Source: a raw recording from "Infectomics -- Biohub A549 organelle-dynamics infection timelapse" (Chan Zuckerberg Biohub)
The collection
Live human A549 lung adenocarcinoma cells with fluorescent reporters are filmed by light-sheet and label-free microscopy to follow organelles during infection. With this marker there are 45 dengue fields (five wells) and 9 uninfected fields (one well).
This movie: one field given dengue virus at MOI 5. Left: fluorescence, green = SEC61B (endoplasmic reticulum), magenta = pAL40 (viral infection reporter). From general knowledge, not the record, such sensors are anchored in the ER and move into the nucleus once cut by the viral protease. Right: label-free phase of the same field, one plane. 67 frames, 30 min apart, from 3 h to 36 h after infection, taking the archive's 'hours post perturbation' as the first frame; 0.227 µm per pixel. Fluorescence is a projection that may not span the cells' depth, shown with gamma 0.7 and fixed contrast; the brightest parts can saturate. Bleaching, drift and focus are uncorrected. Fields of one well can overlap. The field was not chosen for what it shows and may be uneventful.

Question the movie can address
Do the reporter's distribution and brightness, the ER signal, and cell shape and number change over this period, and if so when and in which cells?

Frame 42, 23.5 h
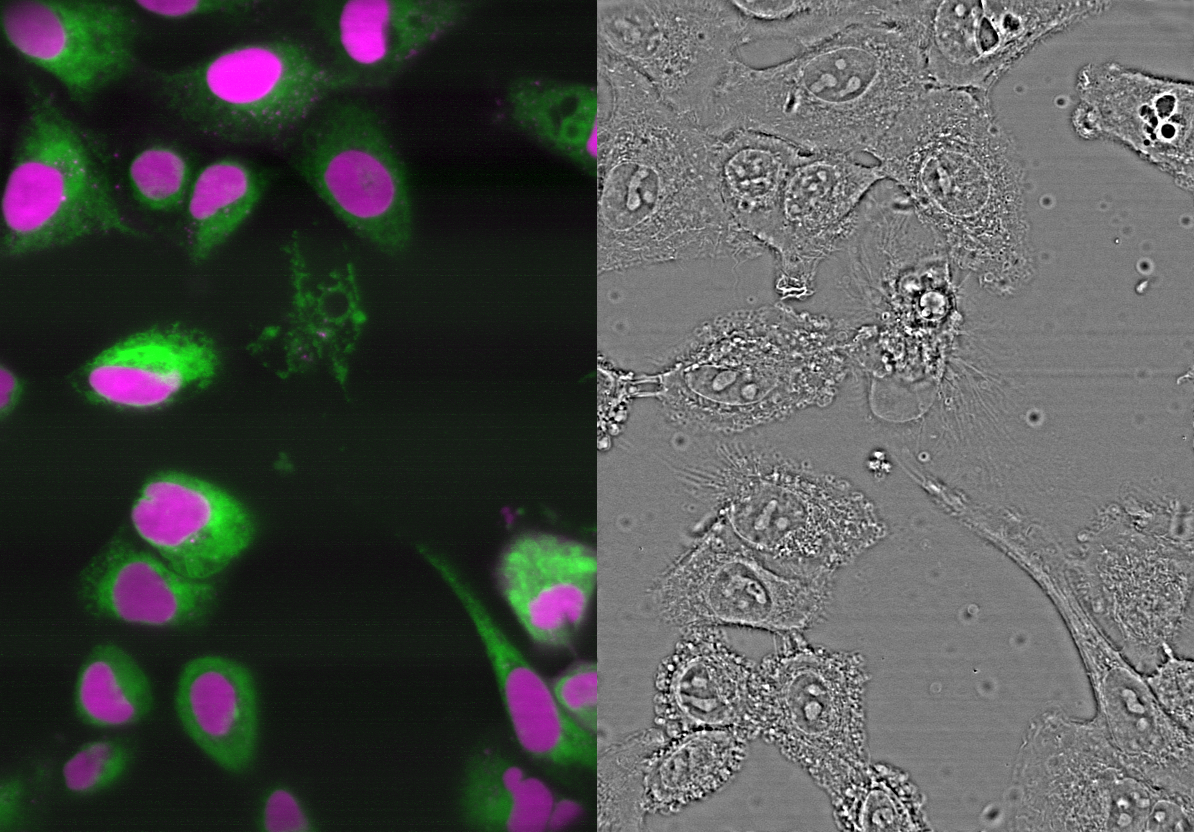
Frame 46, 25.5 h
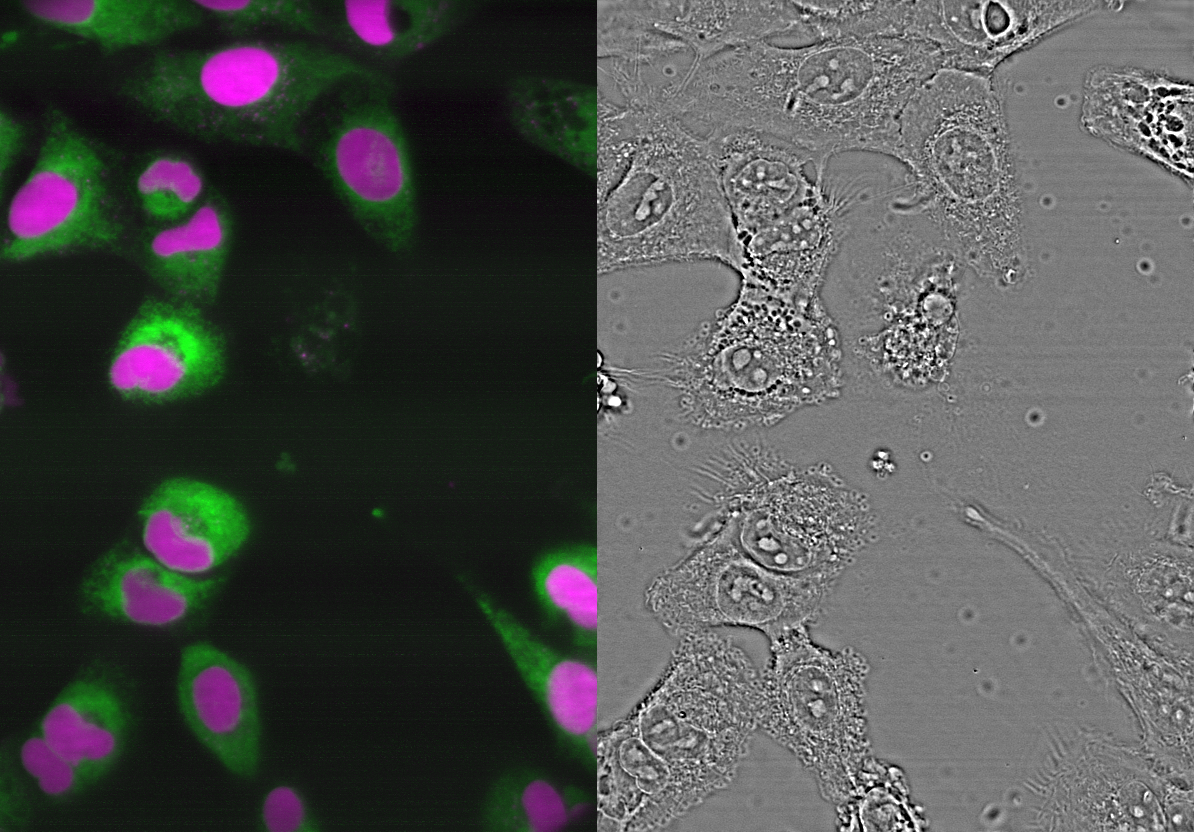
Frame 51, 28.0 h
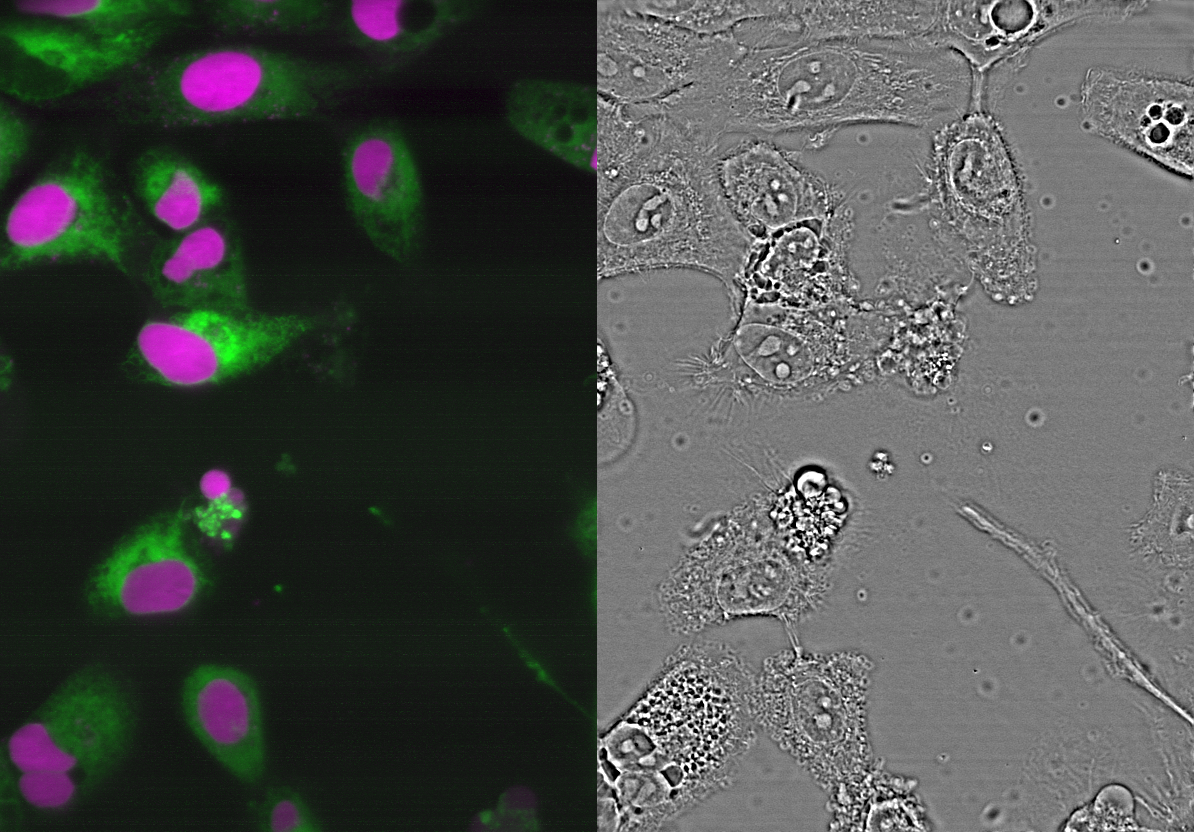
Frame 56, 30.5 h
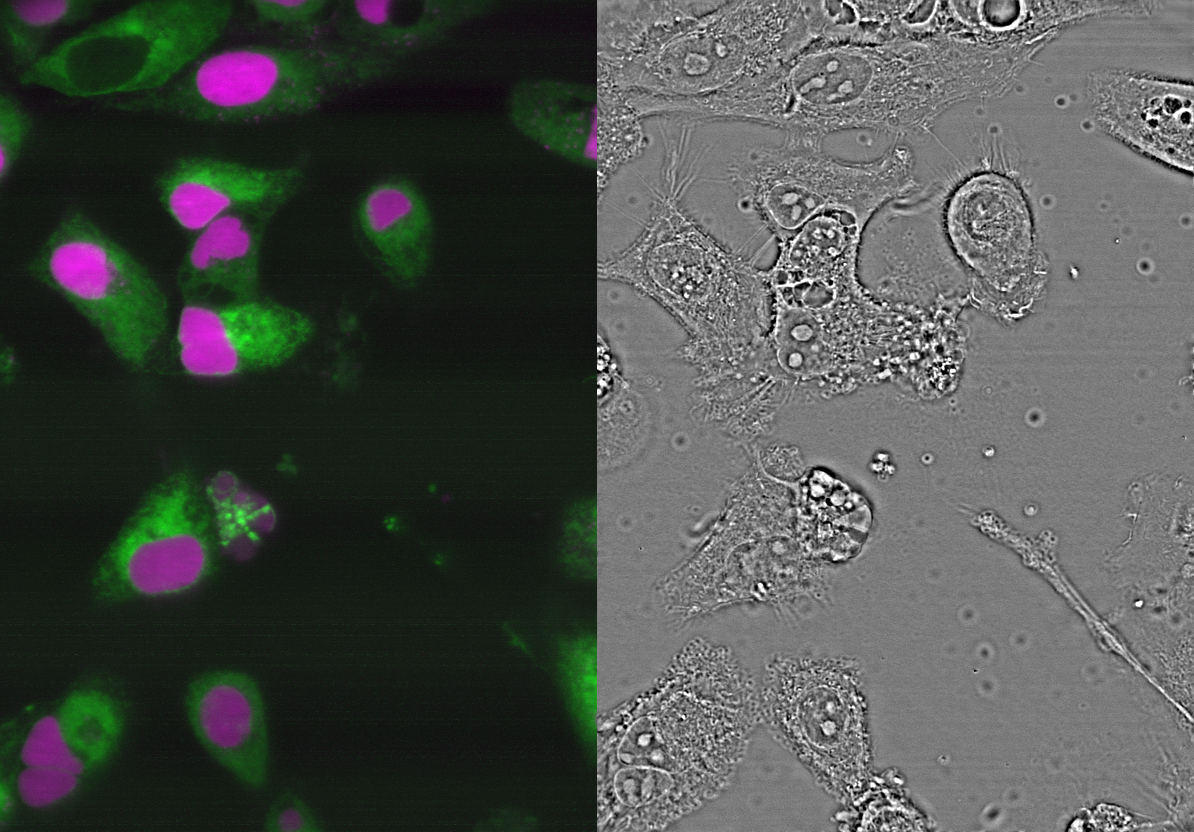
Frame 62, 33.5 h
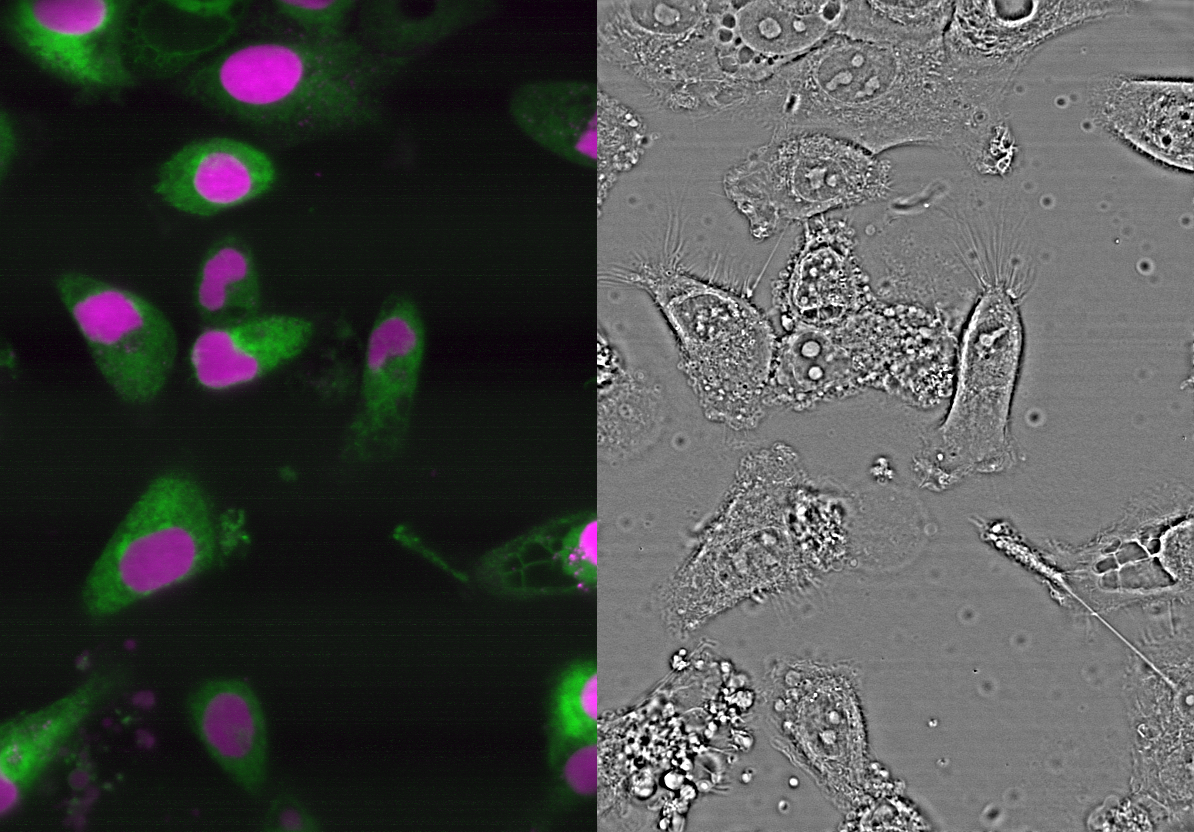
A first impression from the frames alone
ER gathers into a perinuclear ring around a SEC61B-poor core, with recovery in one cell and death in the other. Frames: SEC61B forms a thick ring beside the nucleus at 26.5-27.5 h in the upper bright daughter and loosens by 28.0 h. A similar ring stands beside the paired nuclei at 30.0-31.0 h, and that cell shatters by 32.0 h. In both, the ring accompanies or follows vacuolation. Phase shows a granular core in the first and no vacuole in the second. Established: flaviviruses remodel ER near the nucleus. Inference: the core could be a replication compartment, Golgi and centrosome region, or packed vesicles. A reversible viral compartment would be unexpected.

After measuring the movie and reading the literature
Dengue packs the ER into perinuclear rings
In two dengue-infected cells of this film the endoplasmic reticulum beside the nucleus formed a thick ring around a paler core; one ring loosened and its cell was still there at the end, the other tightened and its cell died.

No stain for virus, Golgi or centrosome exists in these films, so what the ring and core are is inferred. That two rings exist is seen.

In the upper bright daughter, SEC61B forms a thick horseshoe closed by the nucleus at 25.5-27.5 h. Ring over core is 2.0-2.5, then 1.3-1.7 by 28-29.5 h. The ratio was already 2.2 at 24.5 h, and one frame reverses with other centring, so the shape is firmer than the numbers. In the lower-left two-nucleus cell a closed ring tightens from 28.5 to 31 h: rim 0.18 to 0.29 while nearby ER falls from 0.12 to 0.09. It collapses at 31.5 h.

Three details change the first reading. The daughter's ER did not gather at 25.5 h: a bright one-sided mass was there hours earlier, and a dimmer cap returned by 32.5 h. Vacuoles coincide with the ring in the daughter but mostly precede it in the other cell. The core is not empty: in the second cell reporter puncta fill 24-44% of it against 2-5% of the ring, in 6 of 6 frames; the daughter is less clear. Similar puncta in ER-poor patches of uninfected cells suggest the usual Golgi-centrosome zone.

ER concentration is higher in 3 of 3 infected fields than in 2 of 2 uninfected ones from a single well: medians 3.2-3.9 against 1.9-2.3 at 25.5-29.5 h. Part of the gap is present from the start. Clear rings, by eye, occur in 1 of 2 other infected movies (at least 3 cells in B3) and 0 of 2 controls. The automatic hole counter found as many holes in controls, so no ring frequency is claimed.

The nearest known result is the toroidal ER viroplasm of Zika, also seen with DENV2, with the centrosome in its core (PMC8699624). Live ER convergence (PMC10754076) and aggresome-like clustering in A549 (PMC13288479) are also known. The record has no paper.

What is left as new is one loosening and one tightening. The loosening could be a torus tilting or a cell flattening in a projection that may not span its depth. Death does not need a ring: a central cell died near 22.5 h with ER evenly spread in the sampled frames. Staining dsRNA, GM130 and pericentrin at ring stage would settle identity.

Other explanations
1. Aggresome-like ER clustering at the MTOC, about 40% as a contributor, not exclusive of the viroplasm: WNV and ZIKV do this in A549 with viral vesicles in the same structure (PMC13288479). No aggregate or vimentin marker here, so it cannot be separated.

2. Vacuoles and contraction squeeze ER into a ring, about 20% as main cause. For: coincides with vacuoles in cell 1 and overlaps their end in cell 2. Against: cell 2's ring keeps tightening after vacuoles vanish, and the cell 1 mass predates them.

3. The dark core is itself the replication compartment or packed vesicles, about 10%. Against: published dsRNA lies in the ER torus near the core, with centrosome and microtubules in the core; here the core holds reporter puncta.

4. Projection, focus or saturation. As cause of the rings, under 5%: consecutive frames, two cells, cell 2's rim well below saturation. As cause of the apparent loosening in cell 1, about 25%: the projection may not span the cell, and a tilting torus or a cell flattening through the sheet would look like loosening.

5. Ordinary Golgi hole of any cell, about 10% as a full account. For: uninfected cells show puncta in ER-poor patches, and the hole finder gave as many tracks in controls. Against: no thick dense rim seen there.

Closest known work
Nearest: PMC8699624 (opened by passages). ZIKV condenses ER into a compact, mostly toroidal viroplasm beside a bean-shaped nucleus, centrosome in the core; DENV2 forms similar ones, mature at 48 h. Same: shape, place, virus. Differs: SNB19 cells, viral and centrosome markers; the passages read do not give loosening or timing to death in single cells, which is all that is left as new here (one cell each).

PMC10754076 (opened by passages): live ER clusters grow, merge and converge into perinuclear replication compartments (ZIKV in HeLa; DENV also replicates in them). The passages read do not describe loosening or a ring.

PMC13288479 (opened by passages): WNV and ZIKV replication vesicles and modified ER cluster at the MTOC as aggresome-like bodies in A549. Same cell line; not dengue; immunofluorescence.

PMC9640912 (opened by passages): live DENV protease reporter with perinuclear ER signal rising. Similar design; no ring in the passages read.

PMC10505911 (abstract only): proteotoxic stress gives a perinuclear ER compartment that later clears, so reversible perinuclear ER compaction is known without virus.

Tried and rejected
- Automatic hole finder: finds cell 2's ring, but in cell 1 the core merges with the nucleus, and nuclei and vacuoles give false hits. Its tracks (18, 13, 11 infected; 24, 30 uninfected) go against infection dependence if taken at face value; on the contact sheet most control hits were nuclei, rounded cells or small holes. Not used as ring frequency.
- Whole-field brightness ratio: late 6.7-7.6 infected against 3.2-3.6 uninfected, but frame 5 is 6.3-13.1 against 8.8-11.9, so confounded by bright cells and confluence; replaced by a check.
- Cell 1 ring profile depends on centring: frame 48 reverses in a check, and contrast is already high at frame 44 in a check.
- First run printed nothing; rerun.
- Withdrawn from my first draft: 'opposite order' of vacuoles and ring. They coincide in cell 1 and mostly precede in cell 2.
- Not run: puncta null matched for nuclear distance, blinded ring count, following B3 rings to their fate.

